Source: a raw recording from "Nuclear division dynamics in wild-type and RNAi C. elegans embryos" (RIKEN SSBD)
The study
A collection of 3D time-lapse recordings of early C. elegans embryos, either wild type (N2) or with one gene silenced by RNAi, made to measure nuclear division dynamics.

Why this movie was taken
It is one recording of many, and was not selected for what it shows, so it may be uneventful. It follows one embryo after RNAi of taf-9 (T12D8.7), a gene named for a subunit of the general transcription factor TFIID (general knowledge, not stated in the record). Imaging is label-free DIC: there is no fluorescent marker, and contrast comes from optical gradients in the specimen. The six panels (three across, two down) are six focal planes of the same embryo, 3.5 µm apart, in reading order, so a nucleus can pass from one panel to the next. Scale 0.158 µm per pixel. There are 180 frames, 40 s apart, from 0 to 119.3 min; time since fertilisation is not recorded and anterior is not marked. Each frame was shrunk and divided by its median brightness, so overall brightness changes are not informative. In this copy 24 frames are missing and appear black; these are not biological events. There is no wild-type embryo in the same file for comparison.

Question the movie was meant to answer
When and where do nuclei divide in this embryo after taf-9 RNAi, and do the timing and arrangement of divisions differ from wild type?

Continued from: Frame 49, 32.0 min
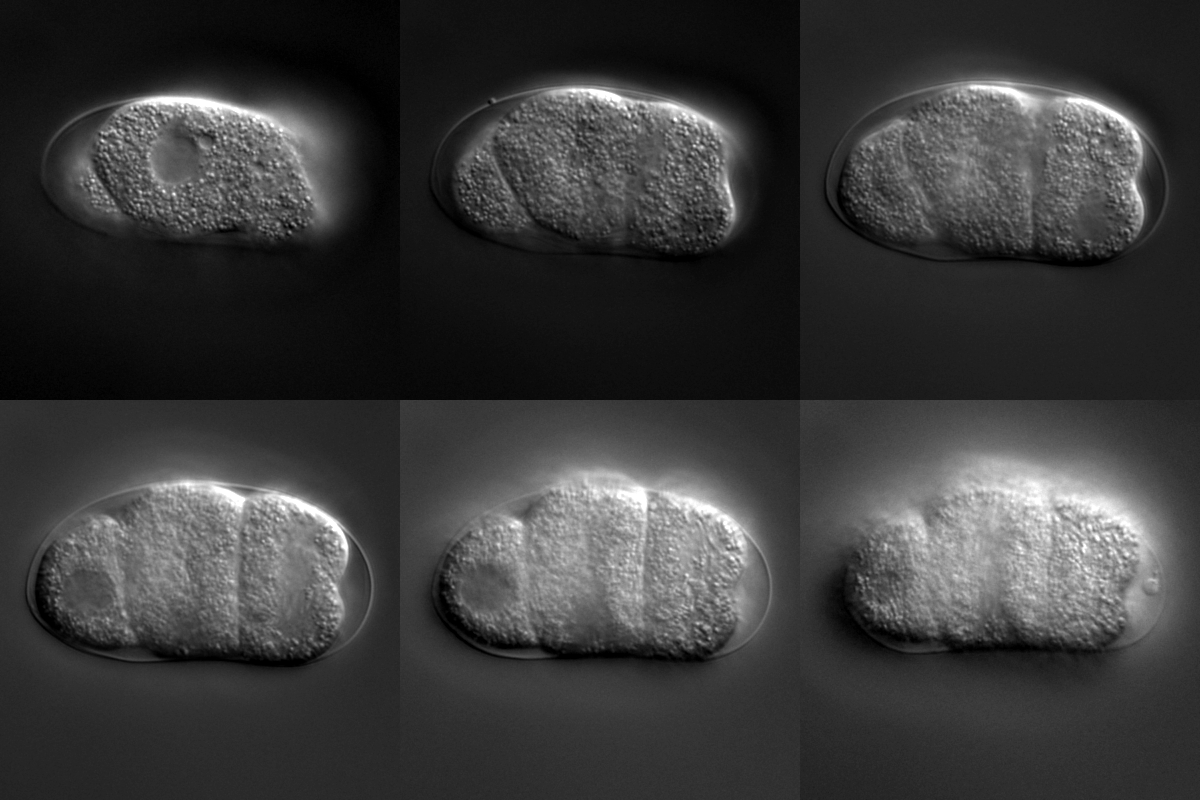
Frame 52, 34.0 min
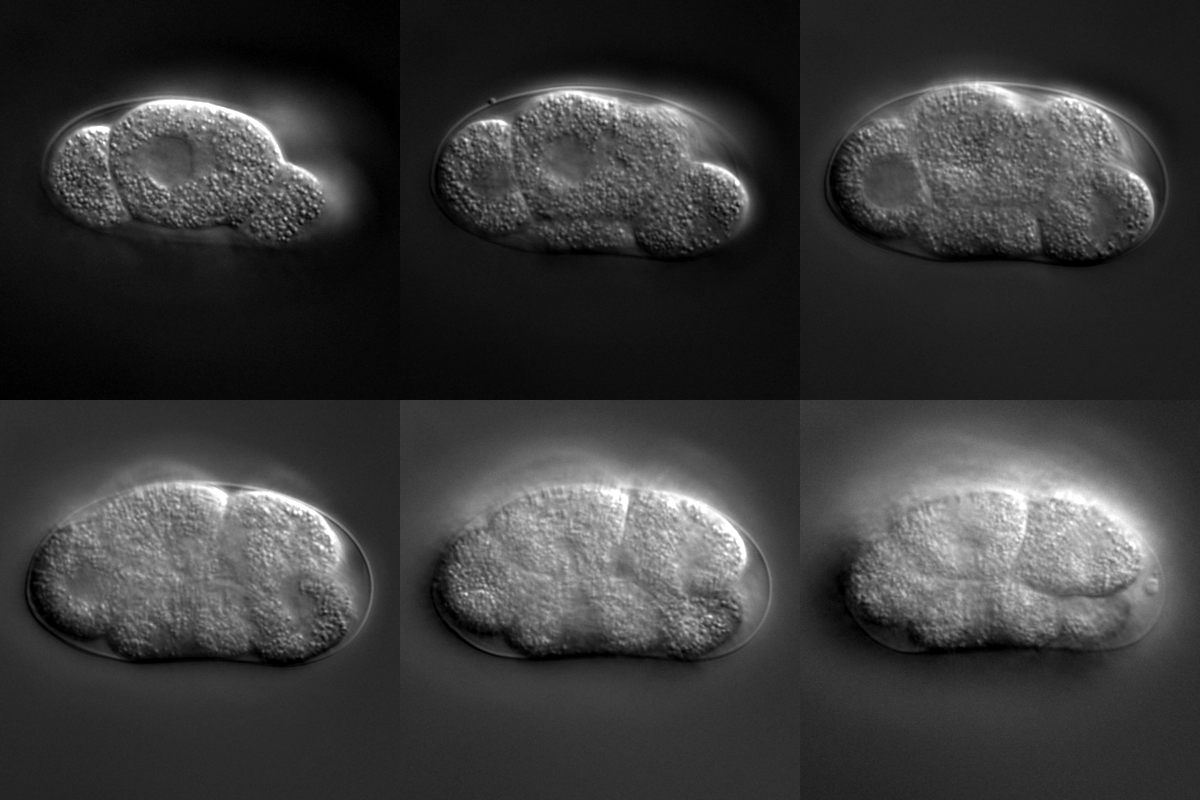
ABa and ABp have divided left-right almost in step, taking the embryo to six cells while EMS and P2 have yet to divide. ABa's furrow deepens through 32.7–33.3 min, and by 34.0 min a curved boundary separates its daughters in the deepest plane. A lengthwise boundary also divides ABp, resolving its uncertain status; ABp probably lagged by about a minute or less.

ABa's daughters are now skewed: one pushes into the anterior gap and toward the ventral surface, while its sister stays farther back and deeper. If the first plane is nearest the viewer and the image is not mirrored, the leading cell is ABal on the left, the wild-type handedness. In other work, chiral actomyosin flows skew these spindles.

P2's nucleus rises from the fourth and fifth planes to the second and third, probably because the dividing AB cells push P2 ventrally. EMS's nucleus lengthens and its edge blurs by 34.0 min, suggesting that EMS is entering mitosis next, with no sign yet of a taf-9 RNAi defect.

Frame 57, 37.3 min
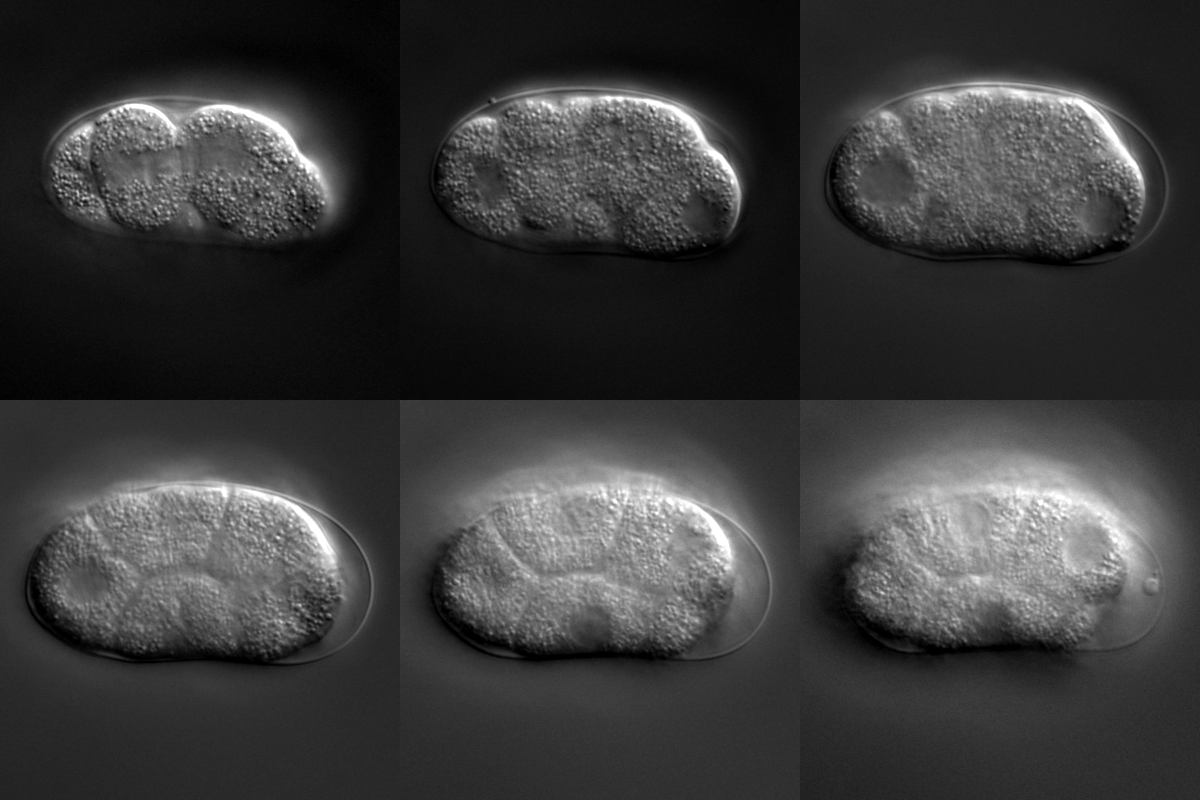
EMS has now divided along the anterior-posterior axis, forming anterior MS and posterior E, the cell touching P2. Its nuclear edge fades at 34.7 min and is gone by 35.3 min. The granule-free area then stretches into a long lengthwise zone at 36.0–36.7 min, consistent with anaphase spindle elongation. By 37.3 min a deep furrow separates the daughters at the ventral surface, though a granule-poor strip, probably spindle midzone, still spans it, so cytokinesis may be incomplete. In wild type, Wnt/Src signals from P2 help orient this spindle; the movie shows only the matching orientation.

P2 keeps its nucleus, remaining the slowest cell. The AB granddaughters regain smooth nuclei and flatten against each other, filling their clefts as the embryo draws back from the anterior shell.

EMS furrows about five minutes after ABa, so the lineage clocks are diverging as expected. Without a wild-type embryo, a slight taf-9 RNAi delay cannot be excluded.

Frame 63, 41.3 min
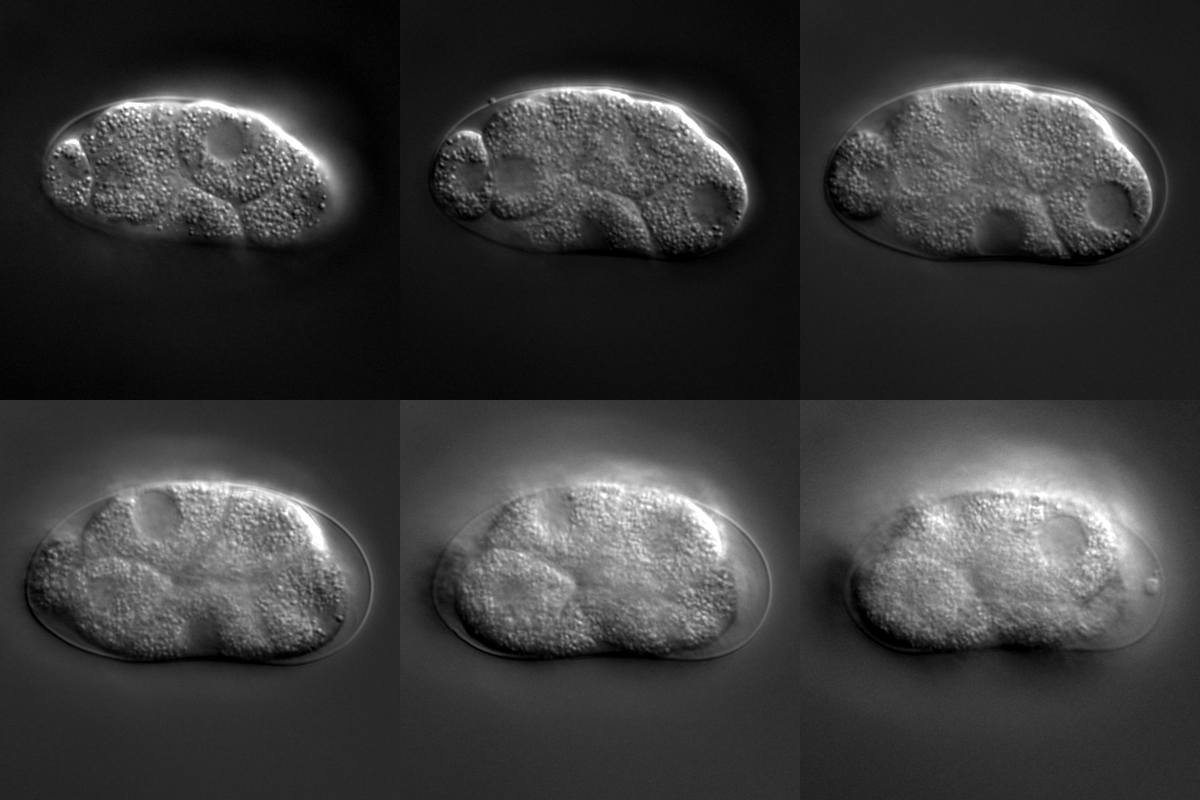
P2 has divided, bringing the embryo to eight cells. Its nucleus persists past EMS furrowing, then loses its clear outline around 38.7–40.0 min. By 41.3 min a distinctly smaller cell, presumptive P3, sits at the posterior tip in the ventral planes against E, while its larger sister, presumptive C, lies deeper and dorsal. The unequal split and P3's place beside E match wild type, where P2's polarity reverses so that the germline daughter forms next to E. P2 cleaves roughly four minutes after EMS, again last.

E and MS finished cytokinesis by about 38.7 min; both re-form nuclei and flatten together. On the left, presumptive ABpl wedges ventrally between E, MS and ABal, its nucleus rising from the fifth to the third plane, probably an early part of its normal ventral and anterior shift.

Order and geometry still look normal. In other work, embryos that fail to make endoderm divide E's daughters early and do not start gastrulating (PMC4152275), so the long cycle and ingression of Ea and Ep will be the more telling tests for taf-9 RNAi.

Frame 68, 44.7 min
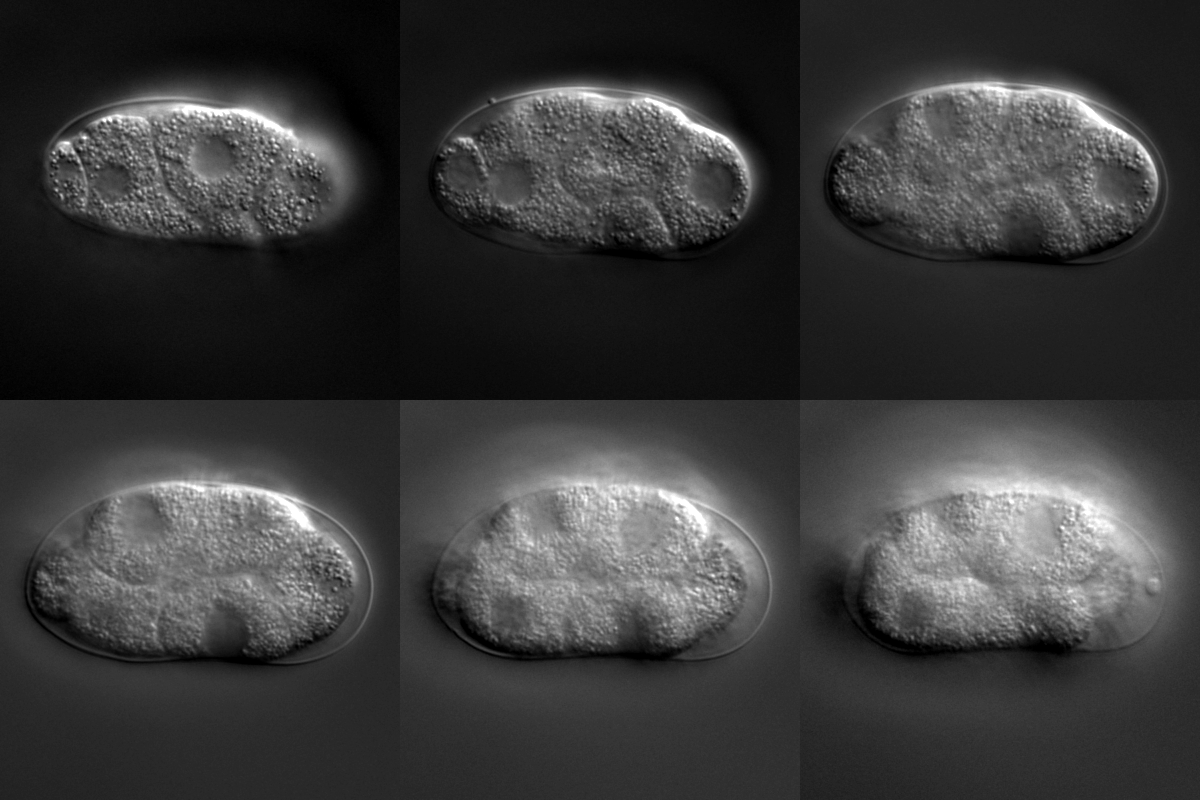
P2's daughters are completing mitotic exit while the AB descendants move toward their next division. C, rounded in the deep planes at 41.3 min, flattens against its neighbours, and a smooth nucleus re-forms in the last two planes by 42.7–43.3 min. P3 keeps a small nucleus at the posterior tip, its contact with E straightening. No new furrow forms, so the embryo still has eight cells.

E's nucleus appears in the first plane from about 42.7 min while remaining in the second, probably reflecting growth plus a ventral shift. That is not ingression, and E and MS remain in interphase. ABpl's cell body and nucleus shift slightly anteriorly, extending the movement seen earlier.

The nuclear edges of ABar and ABpr soften by 44.7 min, possibly because prophase is ending, although focal movement could look similar; ABal's nucleus is large and still bounded. About 11–12 minutes after the previous AB furrows, this shows no obvious taf-9 RNAi arrest.

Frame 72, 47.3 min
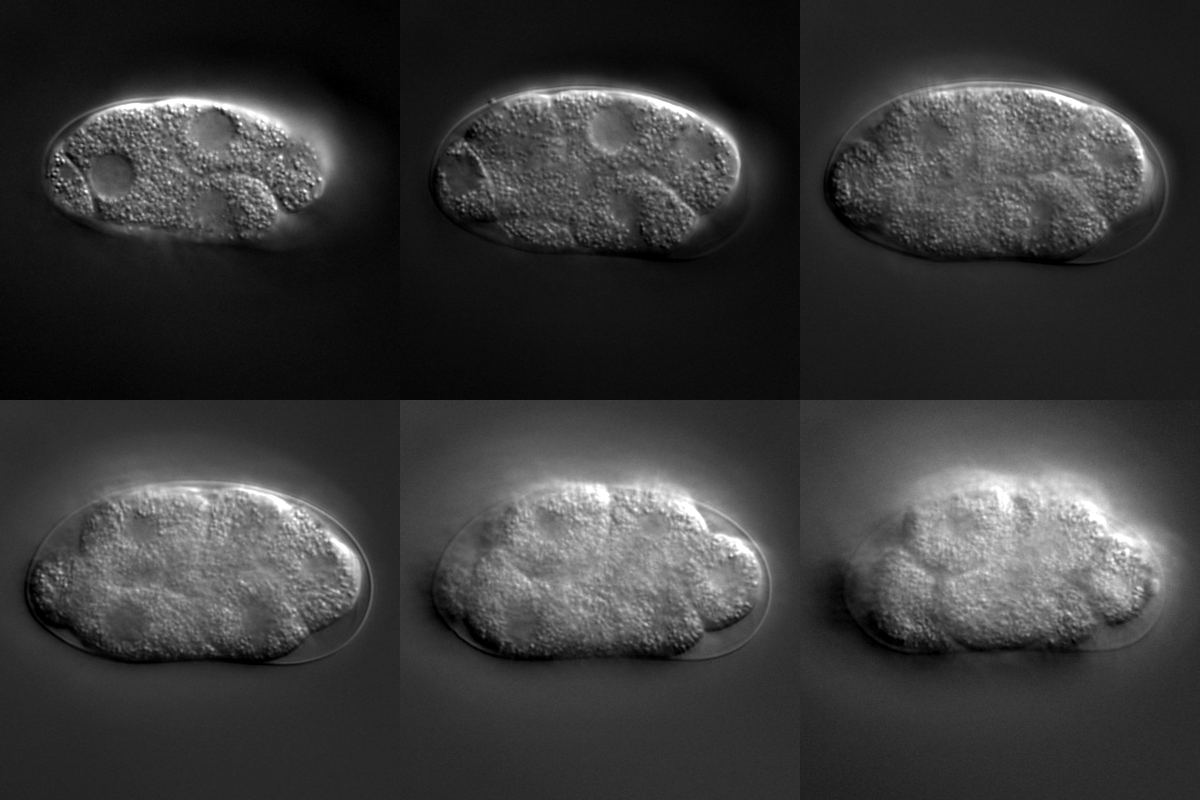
The AB lineage is entering its next round of cleavage, while E, MS, P3 and C remain in interphase. ABal's nucleus fades at 46.0 min and is gone from the ventral and middle planes by 47.3 min, consistent with envelope breakdown. Deep clefts then carve rounded cells from the anterior and dorsal AB region between 46.0 and 47.3 min, and one bulges into the anterior gap. Furrowing is clearly under way, but not every sister pair or completed division can be resolved, so I would not yet call twelve cells.

On the left, ABpl's cell mass rounds up and pushes ventrally through the first planes. MS's nucleus shifts toward the right flank and reaches into the second plane, so MS is probably being displaced by this growing AB contact. E's nucleus becomes sharper and larger ventrally without E sinking inward.

These furrows come about 14 minutes after the previous AB round, perhaps slightly longer than the last interval. Modest lengthening is also normal, so this does not establish a taf-9 RNAi delay.

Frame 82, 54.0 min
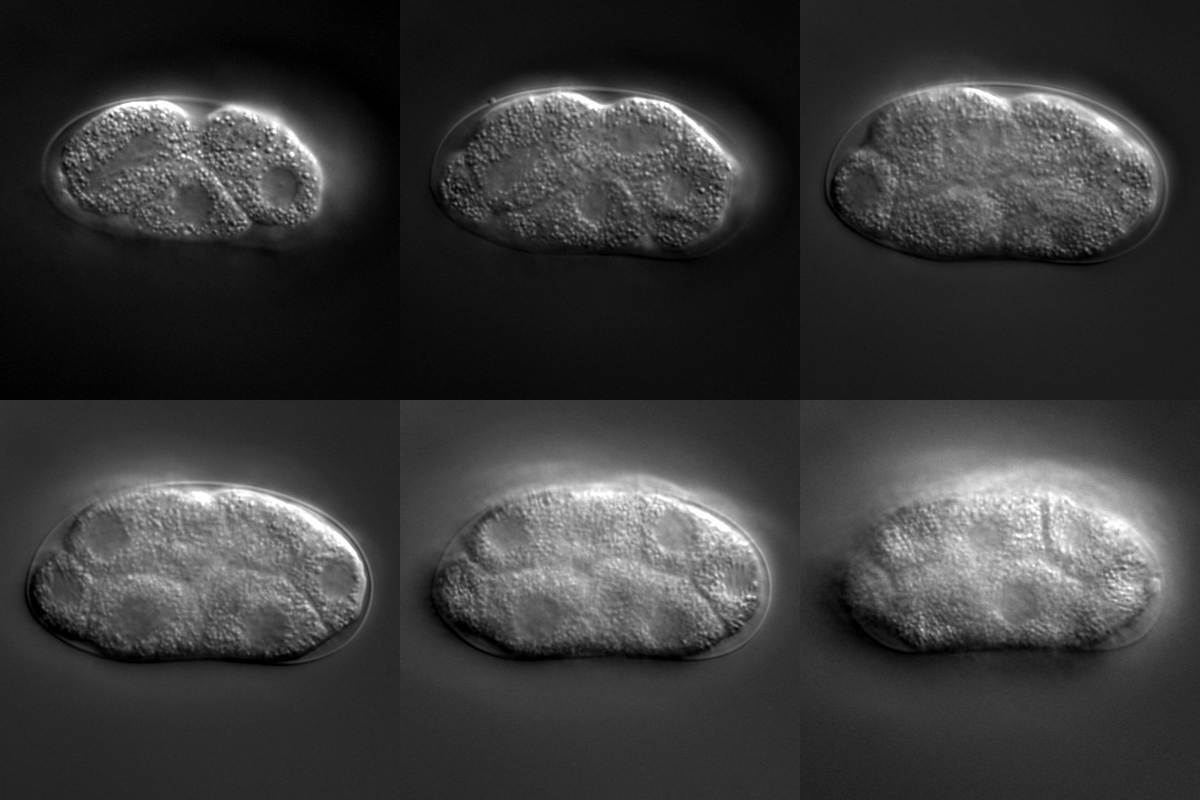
The AB lineage has completed most or all of its third round, giving about eight AB cells, and the EMS daughters are now in mitosis almost together. New boundaries and smooth nuclei appear among the AB descendants from 49.3 min. The cells then flatten together, filling the anterior gap by 54.0 min. The nuclei spread through all planes fit eight AB cells plus MS, E, C and P3, though I cannot trace every sister.

MS, displaced deeper as a left AB descendant moves ventrally, keeps a round nucleus through 52.0 min. By 53.3 min only a drawn-out clearing is left, while E's clearing still holds together, though blurred. By 54.0 min E too has a long oblique clearing, probably a spindle, about 17 minutes after EMS furrowed. MS therefore seems to be level with E or slightly ahead, as in wild type, but the lead is about one frame and MS lies deeper, so I would not lean on it. The deep cleft between E and MS probably reflects mitotic rounding and furrowing. P3 shifts deeper as E extends toward the posterior pole.

Nothing here suggests a taf-9 RNAi defect.

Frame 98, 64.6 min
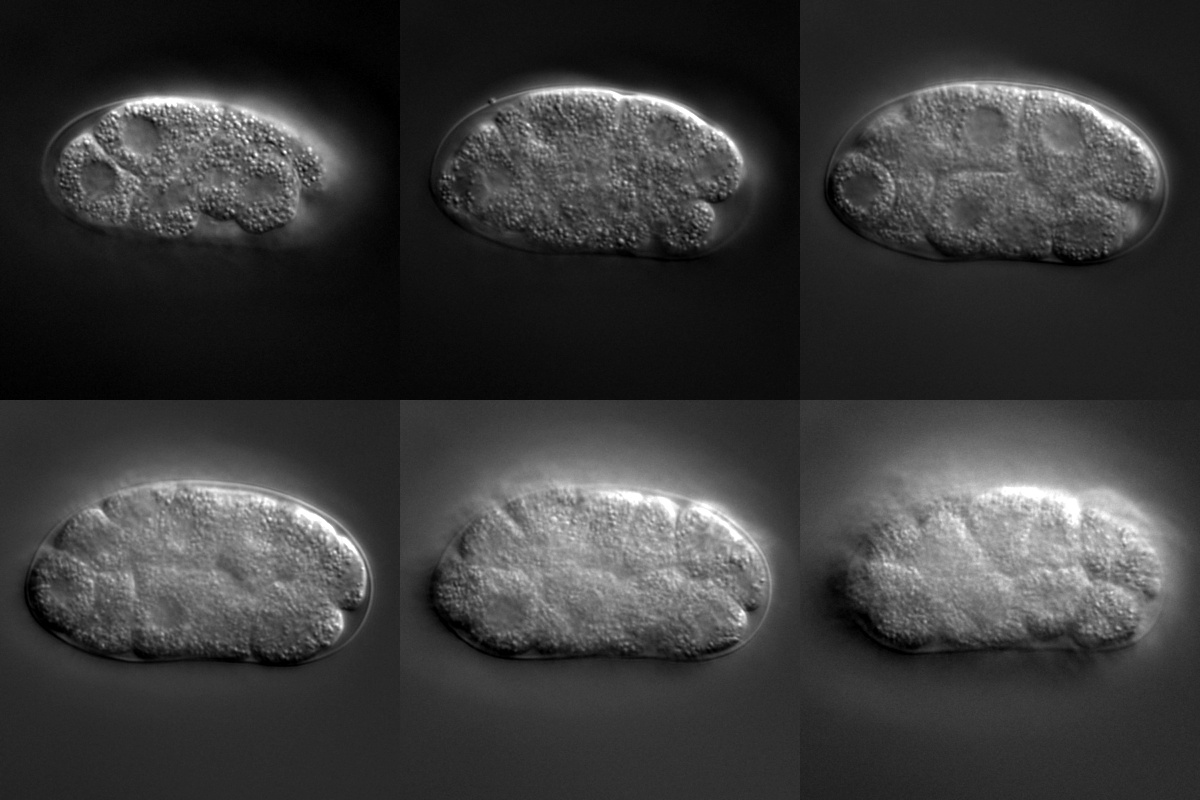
E, MS and C have divided in turn, and the AB lineage is now in its fourth round. By 55.3 min boundaries split E into Ep, near the posterior pole, and Ea, and by 56.7 min two nuclei lie front to back in the former MS territory, presumptive MSp beneath Ea and MSa ahead of it. The sisters E and MS thus divide along the anterior-posterior axis within about a minute or two of each other.

C follows. Its nucleus, carried in the deep left-posterior planes since P2 divided, disappears by 58.0 min; the cell stretches lengthwise and a cleft cuts in at 59.3 min, about 18 minutes after its birth. The AB round comes later: several AB descendants lose their nuclei between about 62.7 and 64.7 min. A ventral-left one lengthens along the axis and is split by 64.6 min, and rounded cells crowd the anterior-left surface. This is about 17 minutes after the last AB round, without obvious arrest.

P3 keeps its round nucleus to 64.0 min. Ea and Ep still reach the ventral surface with sharp nuclei, but are under ten minutes old, so whether they pause and ingress is untested here.

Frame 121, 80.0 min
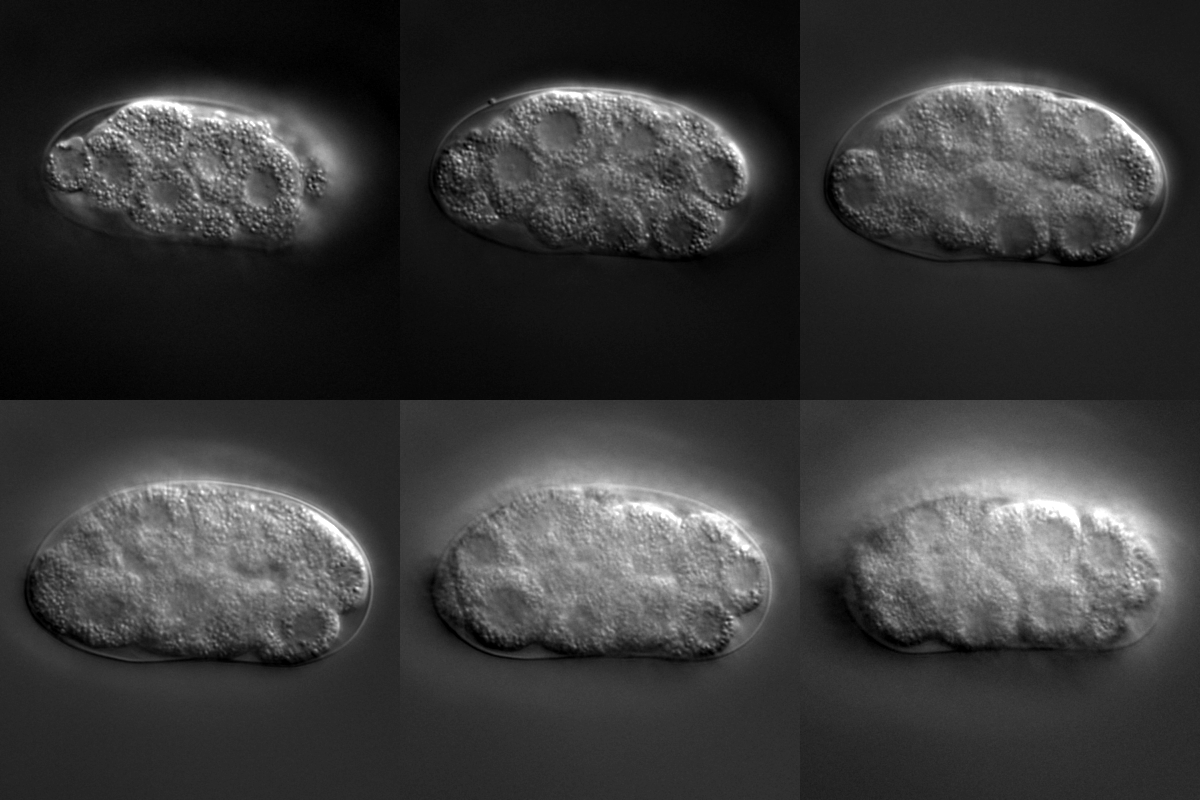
Ea and Ep are pausing while their neighbours divide, the late feature most relevant to transcription. Presumptive MSa and MSp lose their nuclei near 75 min, about 20 minutes after MS divided, and smooth areas return by 78 min. Ea and Ep, just as old, keep sharp, undivided nuclei through 80.0 min, about 25 minutes after E split. In other work MS daughters cycle in 22–24 minutes and Ea and Ep in 40–42 (PMC4152275), so E's daughters appear to have acquired their own clock.

Their nuclei also move inward: Ep's lies mainly in the second plane from about 69 min, and Ea's leaves the first plane for the second by about 77 min. This could begin ingression, but both cells still appear to reach the ventral surface, so nuclear repositioning alone would explain it.

P3 has divided. Its nucleus is lost by 65.3 min and a much smaller cell, presumptive P4, appears ventrally at the posterior tip at 66.0 min beside Ep, with D's larger nucleus deeper. This comes about 25 minutes after P2 cleaved, and the asymmetry matches wild type. Most visible AB descendants hold bounded nuclei. No arrest or early Ea/Ep division is seen after taf-9 RNAi.

